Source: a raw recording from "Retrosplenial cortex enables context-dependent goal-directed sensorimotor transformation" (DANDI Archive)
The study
Thirsty head-fixed mice learn to lick for water within 1 s of a 3 ms deflection of one whisker, but only while one of two background noises plays (alternating every 20 trials); licking after a tone is always rewarded. The authors ask how context changes the flow of cortical activity from sensation to movement.

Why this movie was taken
It is one of many widefield sessions, not chosen for its content. An awake male mouse (97 days; line inferred) carries the calcium indicator jRGECO1a (brighter means more population calcium; single cells unresolved; blood volume also alters brightness). One panel shows dF/F of the left dorsal cortex through the skull, minus each pixel's 25th percentile, from -4.8% (black) to +11.6% (white), without haemodynamic or motion correction. Anterior right, lateral up, midline at bottom; top right corner outside the brain. 200 frames, 0.15 s apart (15 raw frames averaged), 0-29.85 s. Brown noise (whisker rewarded): whisker deflection 2.9 s, first lick about 3.5 s, water; no-stimulus trials at 13.2 and 23.7 s, no lick response. Other movements unlisted. Approximate atlas positions (x from left, y from top, %): whisker S1 (36,42), whisker S2 (34,26), auditory (26,18), tongue/jaw S1 (61,41), tongue/jaw M1 (74,52), anterolateral motor (80,66), whisker M1/M2 (70,81), retrosplenial (43,90).

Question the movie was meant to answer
Does cortical fluorescence change around the whisker, licking and no-stimulus trials, or at other times, and if so where and when?

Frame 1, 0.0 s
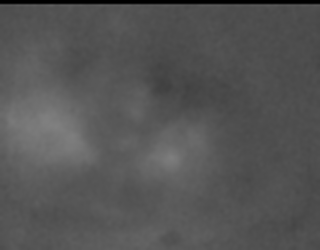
The dorsal cortex of this awake, thirsty mouse links whisker sensation to licking. Normally, a whisker deflection travels through brainstem and thalamus to excite whisker S1 and S2. These areas connect with whisker motor cortex and, directly or indirectly, with the frontal tongue/jaw areas involved in licking. As neurons fire, calcium enters and jRGECO1a brightens. Each patch therefore sums cell bodies, dendrites and axons from many neurons, with blood volume mixed in. The experiment probes whether brown noise, which signals that a whisker touch will be rewarded, lets that touch spread from sensory to licking circuits.

No listed trial event has yet occurred; the deflection comes 2.9 s later. The cortex is nevertheless unevenly active: a broad patch behind whisker S1, probably visual cortex, stands a few percent above its low baseline. A second focus lies medial and posterior to tongue/jaw S1, probably in limb somatosensory cortex, with a weaker extension toward the jaw area. Whisker S1 shows only faint patches, and the frontal licking and whisker motor areas are near baseline. This looks like ongoing activity, perhaps from posture, limb movement or arousal, although one frame cannot separate it from slow vascular signals.

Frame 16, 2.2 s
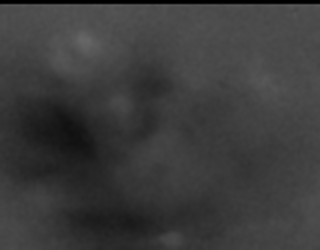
Before any listed stimulus, the posterior cortex passes from steady activity into a series of brief pauses. Probable visual cortex brightens until about 0.9 s (about 4%), then fragments by 1.5 s. It then switches almost frame by frame: down to about -2% at 1.7 s, back to about 1% at 1.8 s, down again at 2.0 s, up to about 2% at 2.1 s and down to about -3% at 2.2 s. Retrosplenial cortex swings with it, while frontal licking areas barely follow. Somatosensory activity goes its own way: the probable limb focus gives way to one near tongue/jaw S1, and at 1.8 s a brief patch appears between whisker and jaw S1.

Swings every 0.3 s probably mean that many posterior neurons fire and fall quiet together; blood volume is unlikely to reverse so fast. In other awake mice, bouts of about 5 Hz voltage oscillation occur in visual cortex and are shared with retrosplenial cortex (PMC12894671). A rhythm that fast would be blurred and aliased here, so its true frequency is unknown. An auditory focus reaches about 3% at 2.1 s and is weaker by 2.2 s, perhaps ongoing activity. Whisker touch will arrive in a changing cortex.

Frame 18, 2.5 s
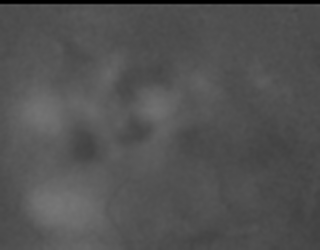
The posterior alternation continues while a sensory population outside it fires, still about 0.4 s before the whisker deflection. At 2.4 s neurons between whisker and jaw S1, probably serving small whiskers, the nose or the upper lip, brighten to roughly 4% above baseline, with weaker activity near whisker S2 and lateral to jaw S1. This is about where the brief patch appeared at 1.8 s, so the same population probably fired again, perhaps driven by facial movement or by internal activity.

Retrosplenial cortex has recovered to baseline at 2.4 s, while probable visual cortex is still about 1.6% low; this is the one trough in the series so far that lasts longer than a frame. By 2.5 s the somatosensory focus is fading and two posterior patches rise 1-2% above baseline, leaving a low pocket between them. Since the earlier rebounds at 1.8 and 2.1 s were each undone within a frame, this one need not mean that the pauses are over. The auditory focus has faded too, which argues against a steady response to the noise. Frontal licking areas show no burst.

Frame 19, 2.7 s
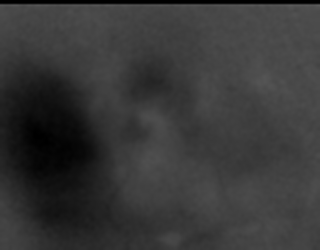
Probable visual cortex drops into the deepest of its repeated pauses, still about 0.2 s before the whisker deflection. The two posterior patches that had just recovered fall from 1-2% above baseline to between -3 and -5% within one frame, and the low pocket between them is absorbed into a single broad trough that includes posterior retrosplenial cortex.

This is the fourth trough in about a second, each followed by a rebound, so posterior neurons are probably firing and pausing together through shared thalamic and recurrent cortical input. The spacing, about 0.3 s apart for most of them, is the fastest this frame rate can show; a faster rhythm, such as the 5 Hz bouts recorded in visual and retrosplenial cortex of other awake mice (PMC12894671), could appear this way through aliasing. Blood volume is unlikely to swing this fast.

The lull is mainly posterior. Whisker S1 slips only to about -1%, the neighbouring facial focus fades with a low patch lateral to it, and frontal licking areas change little.

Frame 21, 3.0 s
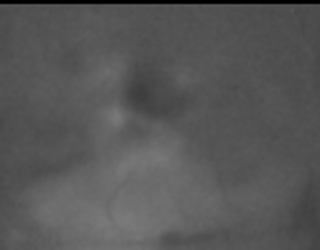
The whisker touch has reached cortex. At 3.0 s, within about a frame of the deflection, a compact patch lights up at whisker S1, with a weaker one at whisker S2, reaching about 3% and 2% above baseline from slightly below it. Their paired positions and timing fit thalamic input exciting S1 and S2. One trial alone could be chance, but the same two sites brighten by similar amounts at the same delay after each of three touches in another recording from this mouse. Just anterior and lateral to whisker S1, the facial region dips below baseline. Touch-evoked suppression of orofacial cortex is known in mice that must delay licking (PMC8285666), but here this region was already low before the touch.

Probable visual cortex rebounds sharply by 2.9 s, then falls back near baseline by 3.0 s, continuing its rapid, shared fluctuations. Meanwhile, signal in medial posterior cortex spreads across retrosplenial and probable limb somatosensory cortex, with a faint extension toward whisker motor cortex. It began around touch onset, so it may be ongoing, arousal-related or partly evoked; near the midline, a small brain shift could add to it. Tongue/jaw and anterolateral motor areas show no focal burst yet, about 0.5 s before the first lick.

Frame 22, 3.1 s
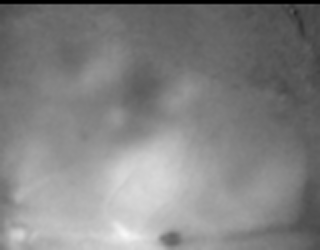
Within about 0.25 s of the touch, activity sweeps across most of dorsal cortex, strongest in probable limb cortex and the adjoining retrosplenial strip rather than in whisker S1. Limb cortex jumps from about 2% to nearly 9% above baseline in one frame, probably as the mouse begins a body or limb movement, although an arousal surge or continued growth of the earlier medial activity could contribute. In a calcium-insensitive control mouse, touch and licking brightened retrosplenial cortex by about 6%, but limb cortex by only about 2%. Much of the midline rise here may therefore be optical, from brain shift or blood, while the limb surge is largely neural. Sharp brightening along the midline and vessel edges fits such a shift.

Whisker S1 and S2 remain local patches, each about 4-5%, but S1 stands out less from its brightening surroundings. Neurons near jaw S1 join in, and the face region between loses its dip. Frontal cortex around and medial to the anterolateral motor area now rises to roughly 5%, about 0.4 s before the first lick; in the control this area darkened. This could be lick preparation, but the widespread rise prevents a specific claim.

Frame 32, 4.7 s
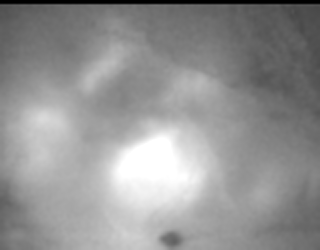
The surge peaks before the first lick, then splits into regional patterns. Limb and retrosplenial cortex reach 10-11% and probable visual cortex about 8% at 3.3 s, roughly 0.2 s before the lick at 3.5 s, so this broad state is not simply caused by licking. Movement before the lick, arousal or the touch itself could drive it, with brain shift adding near the midline.

Whisker S1 loses its sharp touch patch as its signal slips from about 4.5% to 3% by 3.6 s. The cortex around it then forms a pocket ringed by brighter areas, but it climbs steadily to about 4% by 4.7 s. Whisker S1 is therefore outshone rather than silenced, and no inhibition need be assumed. Whisker S2 remains visible as a strip.

Neurons beside and lateral to tongue/jaw S1, together with tongue/jaw M1 and frontal cortex around the anterolateral motor area, peak near 3.6 s, at about 7% and 6%, then lose roughly a third by 4.2 s. This fits lick initiation and tongue and jaw feedback, perhaps with water, although later licks are not listed.

Probable limb cortex stays active, then surges beyond the 11.6% display limit by 4.7 s, suggesting a new limb or postural movement rather than the touch response. This focal surge has no counterpart in a calcium-insensitive control, so it is probably largely neural.

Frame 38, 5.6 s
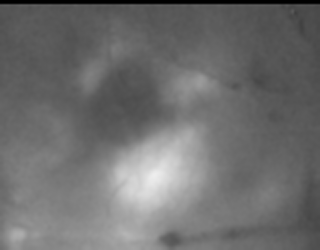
The broad active state that followed touch and licking is winding down, unevenly across cortex. Probable visual cortex quiets first, falling from about 8% to 4% by 5.1 s and 2% by 5.6 s, while the core of probable limb cortex stays beyond the display limit. The saturated area shrinks after 4.7 s, regrows at 5.3 s, mainly along its anterior side, then disappears as the signal drops to about 10% by 5.6 s. Repeated limb or postural movement could sustain it; calcium lingering from the 4.7 s surge would not explain the renewal.

Whisker S1 and adjoining cortex sink from about 4% to near baseline, while whisker S2 fades and the patch lateral to jaw S1 persists, perhaps with continued mouth movement. Much of this drop is shared with surrounding cortex, so it needs no whisker-specific inhibition. Increased blood volume, expected seconds after strong activity, may contribute: fine dark vessel-like lines emerge within limb cortex and the midline darkens anteriorly, though brain shift could also do this. A small posterior midline focus, bright since the touch, fades and regrows to about 5%, possibly retrosplenial or optical.

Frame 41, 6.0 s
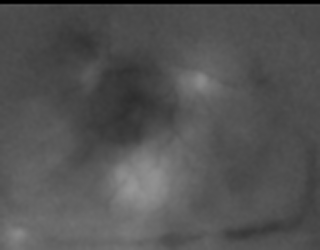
Probable limb and trunk cortex now stops being re-excited: its signal falls steadily from about 10% to 4-5% above baseline in 0.4 s. Halving within a few hundred milliseconds fits jRGECO1a following calcium clearance with little new firing, so a limb or postural movement may have ended. The anterior-lateral part, the side that renewed at 5.3 s, fades before the posterior core, suggesting that its neurons lost drive first.

Whisker S1 sinks 1-2% below baseline, a second low patch forms near auditory cortex, and the whisker S2 strip between them fades. The focus lateral to jaw S1 shrinks but its core holds near 4%, so local drive probably continues there, perhaps from mouth movement. Frontal licking areas show no new burst.

Dark bands deepen and lengthen along the anterior midline and frontal edge. Their vessel-like shape favours delayed blood-volume absorption, which could also exaggerate the cortical dips, although brain shift remains possible.

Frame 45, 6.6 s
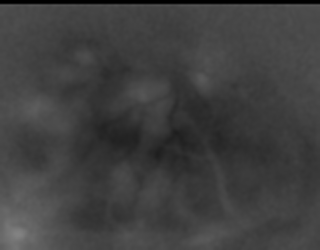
The active state that followed touch and licking has now ended in most of dorsal cortex. Probable limb and trunk cortex loses its last 4-5% and reaches baseline by about 6.5 s, without renewal. The focus lateral to jaw S1 falls over the same period, from about 4% to 2% at 6.3 s and under 1% at 6.6 s, so mouth-related drive outlasts limb drive by little if at all. Frontal licking areas slip slightly below baseline.

Facial somatosensory neurons briefly run against this decline. Just anterior to whisker S1 a small spot recovers from about -0.5% to 1% by 6.3 s, then spreads into a weak strip and patch that is already fading by 6.6 s, while the cortex medial to whisker S1 sinks to about -2.5%. Facial or whisker movement could drive it, or release from suppression.

The anterior midline bands lose their outline by 6.6 s, mainly because neighbouring cortex sinks to meet them; their own signal stays near -1%. Their disappearance therefore does not tell blood volume from brain shift. Fine lines nearer baseline than the surrounding tissue may be vessels, which contain no indicator.

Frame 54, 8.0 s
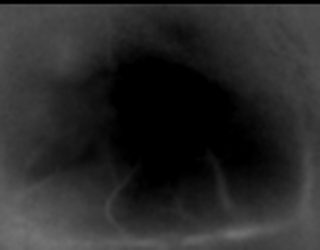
Firing probably collapses across face, mouth and limb somatosensory cortex and their frontal partners, producing the deepest lull so far. A one-frame posterior trough at 6.8 s, down to about -4% in medial visual and retrosplenial cortex, comes first and has mostly cleared by 6.9 s. The signal around and anterior to whisker S1 then falls to about -3%, cancelling the facial recovery I described. A small facial focus briefly reappears at 7.0 s, then is lost. A separate trough forms near tongue/jaw M1 and the anterolateral motor area from 7.2 s. By 8.0 s the two have merged, and jaw S1, tongue/jaw M1, most of probable limb cortex and parts of whisker S1 lie below the display floor (-4.8%), so the true centre cannot be located.

Probable visual cortex initially does the opposite, brightening to nearly 5% by 7.5 s, then plunging to about -2.5% within 0.3 s. That plunge is too fast for blood volume alone and suggests shared loss of drive, perhaps as movement stops and the mouse enters quiet wakefulness. Delayed blood volume could deepen the slower anterior fall, particularly in limb cortex, which had been the most active. Bright vessels against dim tissue do not settle this, since they also appear in a calcium-insensitive control; however, that control shows no comparable somatosensory trough.

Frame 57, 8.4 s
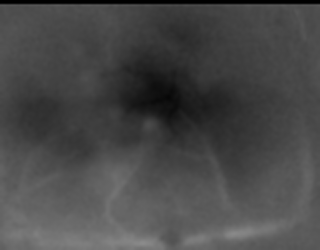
The deep lull lifts within about 0.3 s as neurons across dorsal cortex resume firing, starting near the midline. At 8.1 s face, jaw and limb cortex remain below the display floor, while posterior retrosplenial cortex already stands about 1% above baseline. Probable limb cortex and the frontal areas then climb, and by 8.4 s much of medial cortex is at or about 1-2% above baseline. The last pocket, near -4%, lies between whisker and jaw S1, with a weaker arm toward frontal cortex. At its medial edge, between whisker S1 and limb cortex, a small spot jumps from near the floor to about baseline in one frame, perhaps a local input.

Blood volume should not reverse this fast, so the lull was probably mostly a shared pause in firing. My suggestion that the mouse was settling into quiet wakefulness now looks less likely. Probable visual cortex lags and recovers unevenly, its medial side reaching baseline while a lateral pocket stays near -1.5%. Tongue/jaw M1 and anterolateral motor cortex only return toward baseline, so nothing here indicates a new lick.

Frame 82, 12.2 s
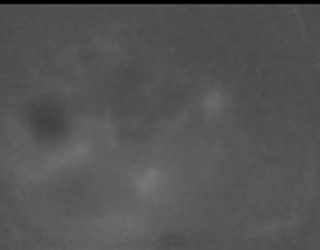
The cortex settles into a calmer state in which small sensory populations take turns firing, without a surge like the one that followed licking. By 9.0 s the deep facial trough has largely filled; a shallower low shifts medially into probable limb and trunk cortex and has mostly cleared by 10.9 s. Foci then reach only about 1-3% above baseline. The anterior edge of whisker S1 and jaw S1 brighten side by side at 10.2 and 10.9 s, then the whisker-side focus fades while jaw S1 persists, perhaps with small facial and mouth movements. At 11.3 s limb and retrosplenial cortex rise together by about 1.5%, with a weaker frontal rise, for one or two frames. Its layout resembles the sweep after the touch at a fraction of the size, so a small body movement or arousal shift may produce it.

Probable visual cortex brightens at 9.0 and 10.8 s, and by 12.2 s a small quiet pocket has an active medial-anterior rim. A limb or trunk spot also appears then. These separate timings suggest local drive. Quiet wakefulness is plausible again, despite my last note. The anterior midline streak fades over about 3 s, slowly enough for blood volume to contribute.

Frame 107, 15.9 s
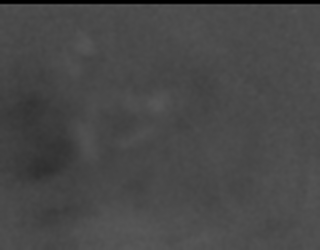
The 13.2 s no-stimulus trial passes without a broad cortical surge: frontal licking areas stay near baseline, as expected without a lick. Facial somatosensory neurons, just anterior to whisker S1, are already active at 12.8 s and peak near 5% at 13.1 s, before the trial, so the trial did not start this activity. Face and jaw cortex then fall below baseline at 13.8 s, with jaw S1 near -2%, return to about 3% at 14.6 s and 15.4-15.6 s, and have mostly faded by 15.9 s. Small spontaneous whisker, face or mouth movements could drive these bouts, or internal activity.

Probable visual cortex switches in parts rather than as one. At 13.2 s its medial part drops with retrosplenial cortex by about 2-3% within a frame, while the lateral part reaches about 4% and holds until 13.7 s. The drop coincides with trial onset, but similar dips occurred without any trial, and retrosplenial cortex was already falling. By 14.7 s the lateral part is low beside an active anteromedial patch; the whole region brightens at 15.4 s and is low again by 15.8 s. Different visual areas or retinotopic zones may therefore receive separate drive, as well as sharing pauses.

A compact auditory focus flashes at 14.4 and 15.1 s and nearly fades by 15.9 s, again unlike a steady noise response.

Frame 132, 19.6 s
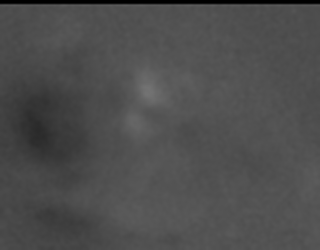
Mouth-related cortex now becomes active without a listed trial. By 16.5 s neurons in and just anterior to jaw S1 reach about 5%, with weaker signal spreading into tongue/jaw M1 and a separate patch at whisker S1. Chewing, tongue movement or an unlisted lick could cause this, although anterolateral motor cortex rises only to about 1.5%. The facial region between these patches stays out, dipping to about -1% by 17.0 s inside an active ring. Local inhibition might hold it down; a shared blood-volume change would not easily make such a pocket.

Probable visual cortex reaches about 5% at 17.0 s as the jaw signal fades, then re-enters the rapid alternation seen before the touch. From 17.4 to 19.4 s it pauses and rebounds again and again, mostly on alternate frames, with the deepest trough near -4.5% at 18.8 s. Retrosplenial cortex swings with it at most of these steps, while frontal licking areas stay almost still. This supports a rhythm shared by the two posterior areas, although some troughs, as at 19.1 s, are confined to visual cortex. At 19.6 s the visual region is low once more, while two facial spots anterior to whisker S1, one within the former pocket, reach about 2%.

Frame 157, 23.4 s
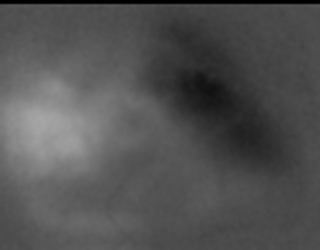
Mouth-related sensory and motor cortex fires in a short burst, then falls quiet together while probable visual cortex stays strongly active. At 22.6 s jaw S1 reaches nearly 5%, joined by facial, anterior limb and whisker S1 cortex at about 3-4% and by weaker tongue/jaw M1, perhaps with a mouth or face movement; anterolateral motor cortex rises little. At 22.8 s a spot just lateral to the jaw S1 centre is still about 4% above baseline. By 23.1 s jaw S1 is below baseline, and by 23.4 s it lies in a trough near -3.5% that runs from lateral face cortex to tongue/jaw M1 and the edge of the anterolateral motor area. Shared loss of input, perhaps as the movement stops, probably silences these connected areas. A fall of this size within about half a second of the burst is too quick for blood volume to be its main cause. It resembles the lull near 7-8 s, but whisker S1 and limb cortex are spared, and it precedes the 23.7 s no-stimulus trial.

Earlier, at 21.0 s, face and jaw cortex fire together more weakly. Probable visual cortex recovers in separate patches at 20.3 s, narrows to an oblique band at 22.2 s, then fills to about 6% by 22.8 s and holds there, again suggesting several local drives. Probable limb or trunk cortex brightens briefly at 21.6 s.

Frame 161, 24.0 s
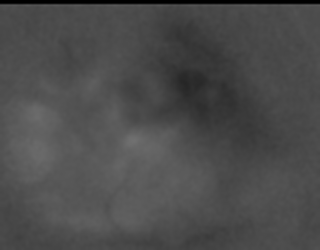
The orofacial lull spreads posteriorly, then lifts, while probable visual cortex winds down. The trough's core stays lateral to jaw S1 until 23.7 s, then at 23.9 s moves just under 1 mm posteriorly, toward the border of jaw and facial cortex, reaching about -4%, so drive is probably withdrawn from neighbouring orofacial zones in turn. Facial cortex nearer whisker S1 sinks to about -2%, while whisker S1 itself slips only slightly below baseline. By 24.0 s facial and tongue/jaw M1 signals have partly recovered within one frame, too fast for blood volume alone and favouring a pause in firing.

As at 8.4 s, a small spot lights up at the trough's medial edge, though about half a millimetre from the earlier one. It lies between whisker S1 and limb cortex, perhaps serving small whiskers or the trunk. It appears by 23.7 s, while the lull is still deep, and reaches about 2% as surrounding medial cortex brightens slightly, perhaps from a small body movement.

Probable visual cortex falls from about 6% to 2%, starting before the 23.7 s no-stimulus trial. Anterolateral motor cortex shows no burst, consistent with no lick response.

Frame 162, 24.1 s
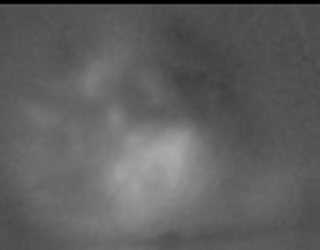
Probable limb somatosensory cortex fires abruptly about 0.4 s after the 23.7 s no-stimulus trial began, without a whisker deflection. Its signal jumps from about 1% to 5-6% above baseline in one frame, strongest in the anterior part toward jaw S1, with smaller posterior foci, as if several body-part zones were engaged unequally. A limb or postural movement could cause this, or an arousal surge.

In the same frame a compact spot at whisker S1 and a patch at whisker S2 rise by about 2% to roughly 3%, at the very sites that lit up after the touch. This S1-S2 pair had stood out together only then, at 3.0-3.1 s. Whisker cortex can therefore produce its touch-like pattern without a deflection, perhaps through self-generated whisker movement or contact. After the touch, S1 and S2 led the limb surge by one frame; here all three rise together, as if one movement drove them. The event also strengthens the view that the earlier limb surge was not simply touch-evoked.

The facial trough continues to fill, and anterolateral motor cortex rises only to about 1%, consistent with no lick response.

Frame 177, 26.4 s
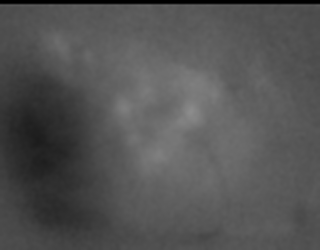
Probable visual cortex, after sharing a brief relay of local sensory activity, now falls silent almost as one. Limb and whisker S1-S2 firing peaks at 24.3 s; the limb signal then decays to about 2.5% by 25.2 s, more slowly than the indicator alone would require, so some drive probably continues. Meanwhile facial cortex just anterior to whisker S1 swings from its lull to roughly 5% at 24.6 s, shifts medially while fluctuating, and fires as strongly again at 25.5 s before dropping sharply by 25.8 s. Rebound excitability could explain the first burst, but the repeats suggest renewed input, perhaps from face movement. A lateral visual focus peaks near 24.9 s, and auditory cortex lights up to over 4% from 25.2 to 25.5 s before waning, again too transient for a steady noise response.

Probable visual cortex dips at 25.9 s, rebounds at 26.1 s as posterior retrosplenial cortex brightens to about 3.5%, and then both fall within 0.3 s, the visual region to about -3%. Blood volume is unlikely to act so fast, so shared loss of drive is probable, in another of the joint posterior swings. Whisker and jaw S1 keep small foci, and anterolateral motor cortex shows no focal burst.

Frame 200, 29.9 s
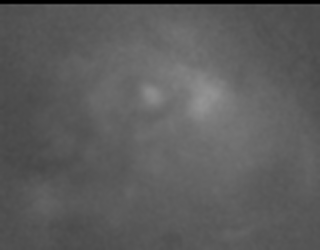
Without another listed trial, limb and orofacial sensory neurons lead by turns. Jaw S1 reaches about 3% at 26.5 s, then probable limb cortex takes over at 27.0 s, also at about 3%. From 27.4 to 27.8 s a facial spot just anterior to whisker S1 fires at about 4% with jaw S1. Limb cortex rises again, peaking anteriorly at 28.0 s while the facial signal is still fading, and broadly at 28.5 s after face and jaw have dipped slightly below baseline. By 29.3 s face and jaw return and limb cortex fades; at 29.9 s both hold near 4%. Alternating body and face movements could cause this, or mutual inhibition, but the phases overlap and two cycles do not establish a rhythm. Anterolateral motor cortex shows no burst, so jaw activity again need not mean licking.

Probable visual cortex recovers by 26.8 s, falls broadly at 27.4 s and stays low, at about -2%, in a shrinking pocket until 28.4 s. It then rises to nearly 5% at 29.5 s and drops near baseline by 29.7 s, following its own timing.

Across the recording, the largest surge followed touch and licking. Neither no-stimulus trial produced one comparable, although the limb burst at 24.1 s repeated part of its layout at about half the size. Local activity never stopped, so one rewarded trial cannot separate touch, movement and arousal.

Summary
Whisker touch normally excites whisker S1 and S2, which can recruit motor and licking areas. In this awake mouse, touch and licking were superimposed on cortex that was never silent. Between 1.7 and 2.9 s, before any touch response, probable visual and retrosplenial cortex paused and rebounded repeatedly, often on alternate frames. At 3.0 s, about a frame after the deflection, small patches appeared at whisker S1 and S2. By 3.1 s signal was widespread and strongest in probable limb and retrosplenial cortex, peaking at 3.3 s, before the first lick. Jaw and frontal cortex peaked near 3.6 s, and limb cortex surged beyond the display limit at 4.7 s, probably with body movement. This state faded by about 6.5 s. Face, jaw and limb cortex then fell into a deep lull at 8.0 s, mostly lifted by 8.4 s. Afterwards visual, facial, jaw and limb populations brightened in changing combinations. The posterior alternation returned at 17.4-19.4 s, a mouth-area lull came at 23.4 s, and at 24.1 s limb cortex fired with the whisker S1-S2 pair, without touch.

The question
Yes for where and when, only partly for why. Fluorescence clearly changed around the whisker trial: locally in whisker S1 and S2 at 3.0 s, as after three touches in another recording of this mouse; across dorsal cortex from 3.1 s; and in jaw and frontal cortex near 3.6 s. In a calcium-insensitive control mouse, touch and licking also brightened the midline, so that part may be optical, but limb cortex changed by no more than about 2%. The 13.2 s no-stimulus trial brought no broad surge. The one at 23.7 s was followed 0.4 s later by a limb and whisker S1-S2 burst about half as large as the first sweep. Anterolateral motor cortex showed no burst at either. Large changes also occurred at other times: the lull at 8.0 s, jaw activity at 16.5 and 22.6 s and the posterior swings. One whisker trial, without video of behaviour or correction for blood and brain motion, cannot separate touch, licking, movement and arousal. With only brown noise, this clip cannot test context.

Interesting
1. Probable limb cortex outshone whisker S1 after touch (3.1, 4.7 s) and fired again at 24.1 s, when whisker S1 and S2 also lit up at their touch sites without a deflection. Body and whisker movement may accompany trial engagement and mimic part of a touch response. I am fairly sure of the pattern, less of the cause. Limb and whisker video with motion-corrected imaging would test it.

2. Face, jaw and limb cortex fell below the display floor at 8.0 s and largely recovered by 8.4 s; a weaker orofacial lull at 23.4 s followed a jaw burst by less than a second. As each lifted, a small spot lit at the medial edge, about half a millimetre apart in the two cases. Rapid recovery suggests paused firing, with blood volume perhaps deepening the first trough. Confidence is moderate. Haemodynamic correction and electrode recordings would test it.

3. Probable visual and retrosplenial cortex swung together by several percent, often on alternate frames, at 1.7-2.9 s and 17.4-19.4 s, while frontal cortex hardly moved. This may be an aliased form of the roughly 5 Hz rhythm those areas share in other awake mice (PMC12894671). I am confident of the swings, less of their frequency. The original 0.01 s frames, haemodynamic correction and pupil video would test it.

